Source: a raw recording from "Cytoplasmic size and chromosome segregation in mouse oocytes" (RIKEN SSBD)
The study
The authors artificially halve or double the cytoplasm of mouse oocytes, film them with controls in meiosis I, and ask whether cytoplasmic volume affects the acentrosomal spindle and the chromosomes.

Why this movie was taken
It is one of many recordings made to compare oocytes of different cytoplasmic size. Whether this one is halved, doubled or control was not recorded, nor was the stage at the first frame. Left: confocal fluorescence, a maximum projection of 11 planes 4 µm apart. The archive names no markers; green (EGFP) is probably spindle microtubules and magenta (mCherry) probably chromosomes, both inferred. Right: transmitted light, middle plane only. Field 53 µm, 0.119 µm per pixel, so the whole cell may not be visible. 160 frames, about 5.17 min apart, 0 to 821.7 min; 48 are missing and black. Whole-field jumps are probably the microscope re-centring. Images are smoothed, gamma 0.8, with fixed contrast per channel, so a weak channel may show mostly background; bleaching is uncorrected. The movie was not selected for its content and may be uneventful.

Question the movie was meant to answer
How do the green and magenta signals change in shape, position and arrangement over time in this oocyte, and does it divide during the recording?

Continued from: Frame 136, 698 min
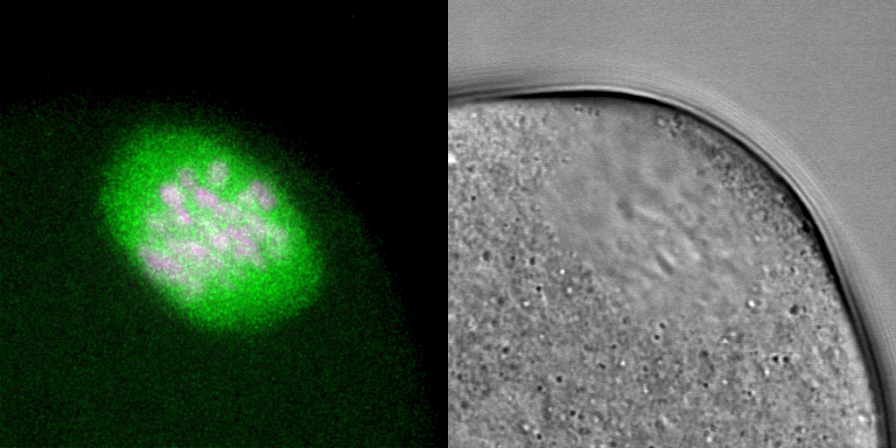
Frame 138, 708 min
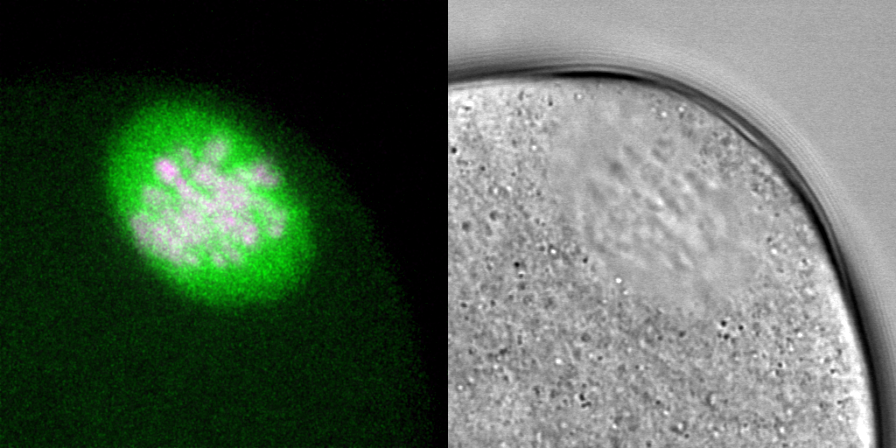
The oocyte still has not sorted its chromosomes into two sets, and its spindle is holding them in a loose cloud rather than a belt. Over ten minutes the cloud stays about 14 µm long along the axis, and chromatin fills its middle. The gaps seen at 698 min look smaller, but both signals are slightly brighter here, so that change may be partly apparent. The filled middle still argues against anaphase, because homologues moving poleward should empty it.

Several small, compact bodies now line the edge next to one cap, while at the opposite edge a bright body trails a thin strand along the axis, probably a bivalent under tension. In transmitted light many bodies remain rods lying along the spindle axis, about as well aligned as at 698 min, which fits bivalents that are mostly still joined.

The spindle keeps its shape, about 28–29 µm long, with its centre about 13–14 µm from the margin and its flank toward the cortex. The oocyte shows no furrow or polar body in view.

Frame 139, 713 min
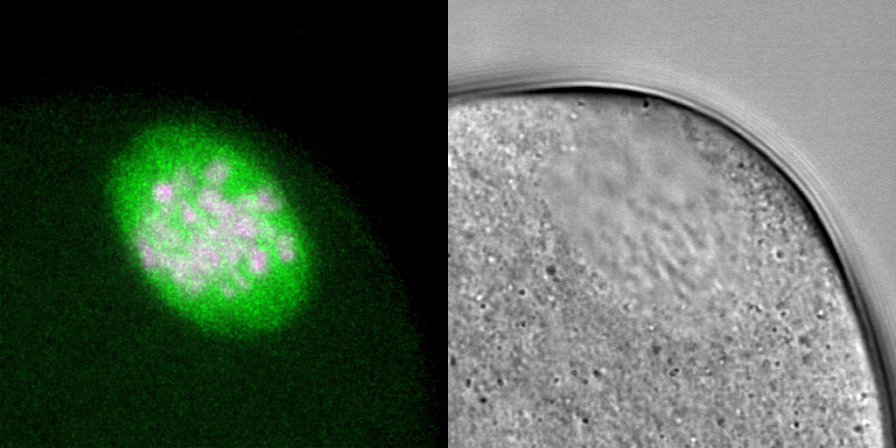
The oocyte is still spreading its chromosomes along the spindle rather than sending two sets to the poles, more than ten hours after nuclear breakdown. The thin strand on the bright body near one cap has faded, leaving that body and a smaller one about 4 µm apart. A bivalent may have lost its last connection and released its homologues, but the strand may also have shifted between the widely spaced planes, or two neighbours may have been lined up at 708 min.

Other compact bodies stand clearer of the cloud toward the opposite cap, including a two-lobed one at the cortex-facing flank. The cloud lengthens by only about 1 µm and chromatin still fills its middle, so a coordinated anaphase I remains unlikely.

Transmitted light still shows parallel rods through much of the spindle, so most bivalents are probably joined. In fluorescence the bodies look slightly shorter along the axis, which could be an early tilt or relaxation. The spindle keeps its length and orientation, and no furrow or polar body appears.

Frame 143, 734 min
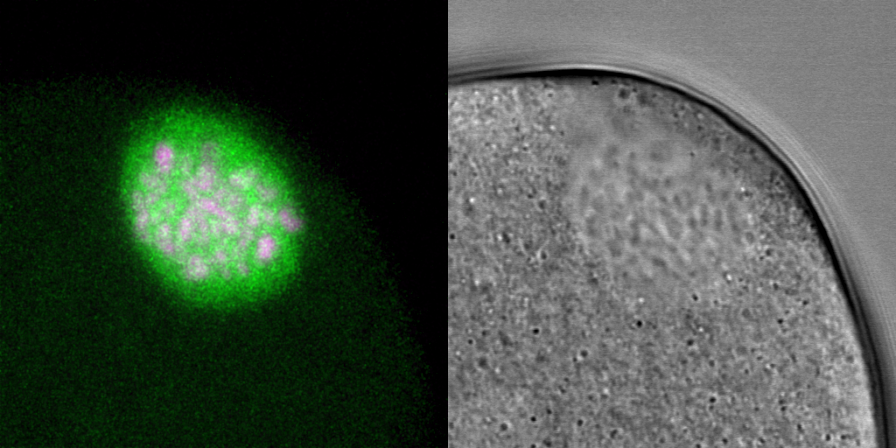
The oocyte is probably starting to tip its spindle out of the image plane, with no two chromosome sets, about 10.7 hours after nuclear breakdown. Between 713 and 734 min the presumed microtubule mass shortens by nearly 2 µm, to about 27 by 21 µm, with little change in width, as a tilt of roughly 30° would produce. The rods lose their projected length at the same time: they shorten by 724 min, and by 734 min short bodies lie across most of the spindle, as expected when bivalents turn toward the viewer. Microtubules show between them and both caps look thinner. One bright body lies nearer one cap, and another stands at the cortex-facing rim.

Widespread separation of homologues is less likely. About 35–39 bodies can be resolved, much as between 171 and 233 min, whereas two genomes of separated homologues would approach 80. Crowding could hide some, so a few may have come apart. The cloud covers about 16–17 µm along the axis but only 14 µm across it, more than a tilted tight belt should, so some true scatter along the spindle probably remains. A shorter spindle with chromatin filling the middle does not fit an orderly anaphase I.

The spindle remains about 12–13 µm from the margin, with no furrow or polar body in view.

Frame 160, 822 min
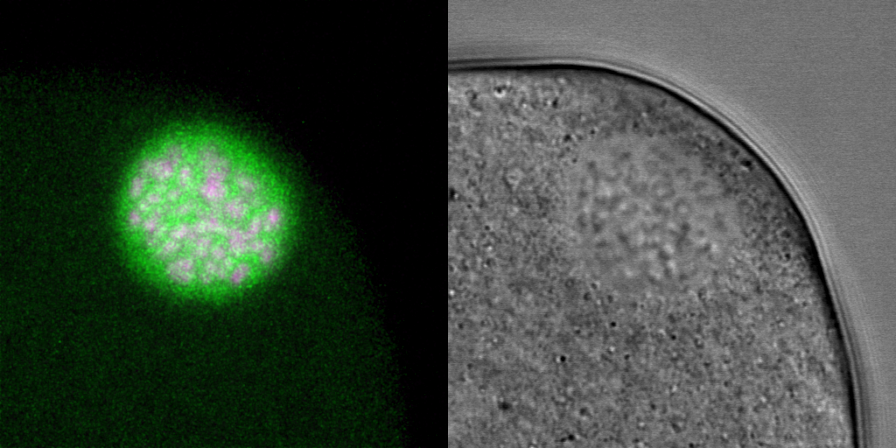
The oocyte has probably turned its spindle so that we now look mostly along its axis, and it ends the recording in meiosis I about 12 hours after nuclear breakdown. From 734 min the presumed microtubule mass shortens steadily from about 27 to 23 µm, while its width stays near 21–22 µm; at constant true length that means a tilt of roughly 60°. A collapse into a ball should have widened it more, although lost microtubules could hide that. In a one-nucleus oocyte of this series, a spindle became shortened and dotted in the same way, returned to a side view with an ordinary belt, and then separated its homologues.

The chromosomes fill a disc about 17 by 14 µm, much as expected for a loose belt seen nearly face-on. The rods in transmitted light become compact dots with no common direction, fitting bivalents viewed end-on. Roughly 35–43 bodies are resolved in the last 40 min, close to the 40 bivalents of two genomes and about twice the 20 found by the same count in that other oocyte end-on. Most homologues therefore probably remain joined, though lost bipolarity remains possible.

No two chromosome sets, furrow or polar body appear in view. Three one-nucleus oocytes of this series separated their homologues about 7, 8.5 and 11 hours after nuclear breakdown, so this one is later, perhaps held by an active checkpoint, but the movie cannot show the cause.

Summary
A mouse oocyte builds its meiosis I spindle without centrosomes, by sorting microtubules around its chromosomes into two poles. This cell begins in prophase with two germinal vesicles, so it is probably a fused, doubled oocyte. Both envelopes break down between 78 and 93 min. The two chromosome sets gather into one presumed microtubule ball by 124 min, and by 171 min chromosomes spread over it as about 30–35 resolvable bodies, where one genome gives 20 bivalents. A bipolar axis appears around 248–274 min, probably through motor-driven sorting. Bivalents form a loose belt by 341–388 min. The spindle becomes oval mainly by narrowing, from about 25 to 20 µm wide between 305 and 548 min, while its length stays near 27–30 µm. It comes to lie close to the cortex, but turns its flank toward it. Individual chromosomes keep leaving and rejoining the belt, and from about 640 min the belt broadens along the spindle. After 713 min the spindle also looks progressively shorter and the bivalents become dots, so it is probably turning end-on.

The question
The chromosomes change from perinucleolar rings (0 min) to compact bodies over a microtubule ball (191 min), then a belt of parallel rods across an oval spindle (481 min), a broader cloud (672 min) and a filled disc (822 min). The spindle moves from about 24 to 12–14 µm from the visible margin by about 600 min and then stays there, though cell turning and focus could contribute. The oocyte does not visibly divide: no frame shows two separated sets, a furrow or a polar body, about 12 hours after nuclear breakdown. In three one-nucleus oocytes of the same series, two sets appear abruptly at about 7, 8.5 and 11 hours. The roughly 35–43 bodies resolved at the end suggest that most of about 40 bivalents are still joined, but a few separations cannot be excluded because of tilt, 4 µm planes and missing frames. Marker identities are inferred.

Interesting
1. Two nuclei break down within one 15-min window and their chromosomes share one spindle. Shared cytoplasm may synchronise CDK1 activation and let the microtubule arrays coalesce. I am fairly sure of the two nuclei, less of the cause. Test: fuse oocytes at different stages, with a CDK1 sensor and differently labelled chromosomes.

2. Chromosomes repeatedly leave the belt (465, 537, 599 min) and anaphase is not seen, later than in the three oocytes above. In other mouse oocytes cut to half volume, a single bivalent can sustain the checkpoint (PMC3220673), and too little KIF11 leaves a partly bipolar spindle and delays anaphase (PMC12457643). Here unstable attachments, a broad spindle loaded with two genomes, a large cytoplasm or light damage may each contribute. I am moderately sure of the instability, unsure of the cause. Test: track kinetochores and Mad2, inhibit Mps1, and compare one- and two-genome oocytes of equal volume with unimaged controls.

3. The spindle swings near the cortex by 501 min and ends with its axis apparently close to the viewing direction. Weak pole anchoring could misplace polar body extrusion, but whole-cell rotation may explain it, and a one-nucleus oocyte in the series also turned end-on and back before separating its homologues. I am moderately sure of the turning. Test: image the whole cell with finer planes and cortical actin, then perturb formin-2.

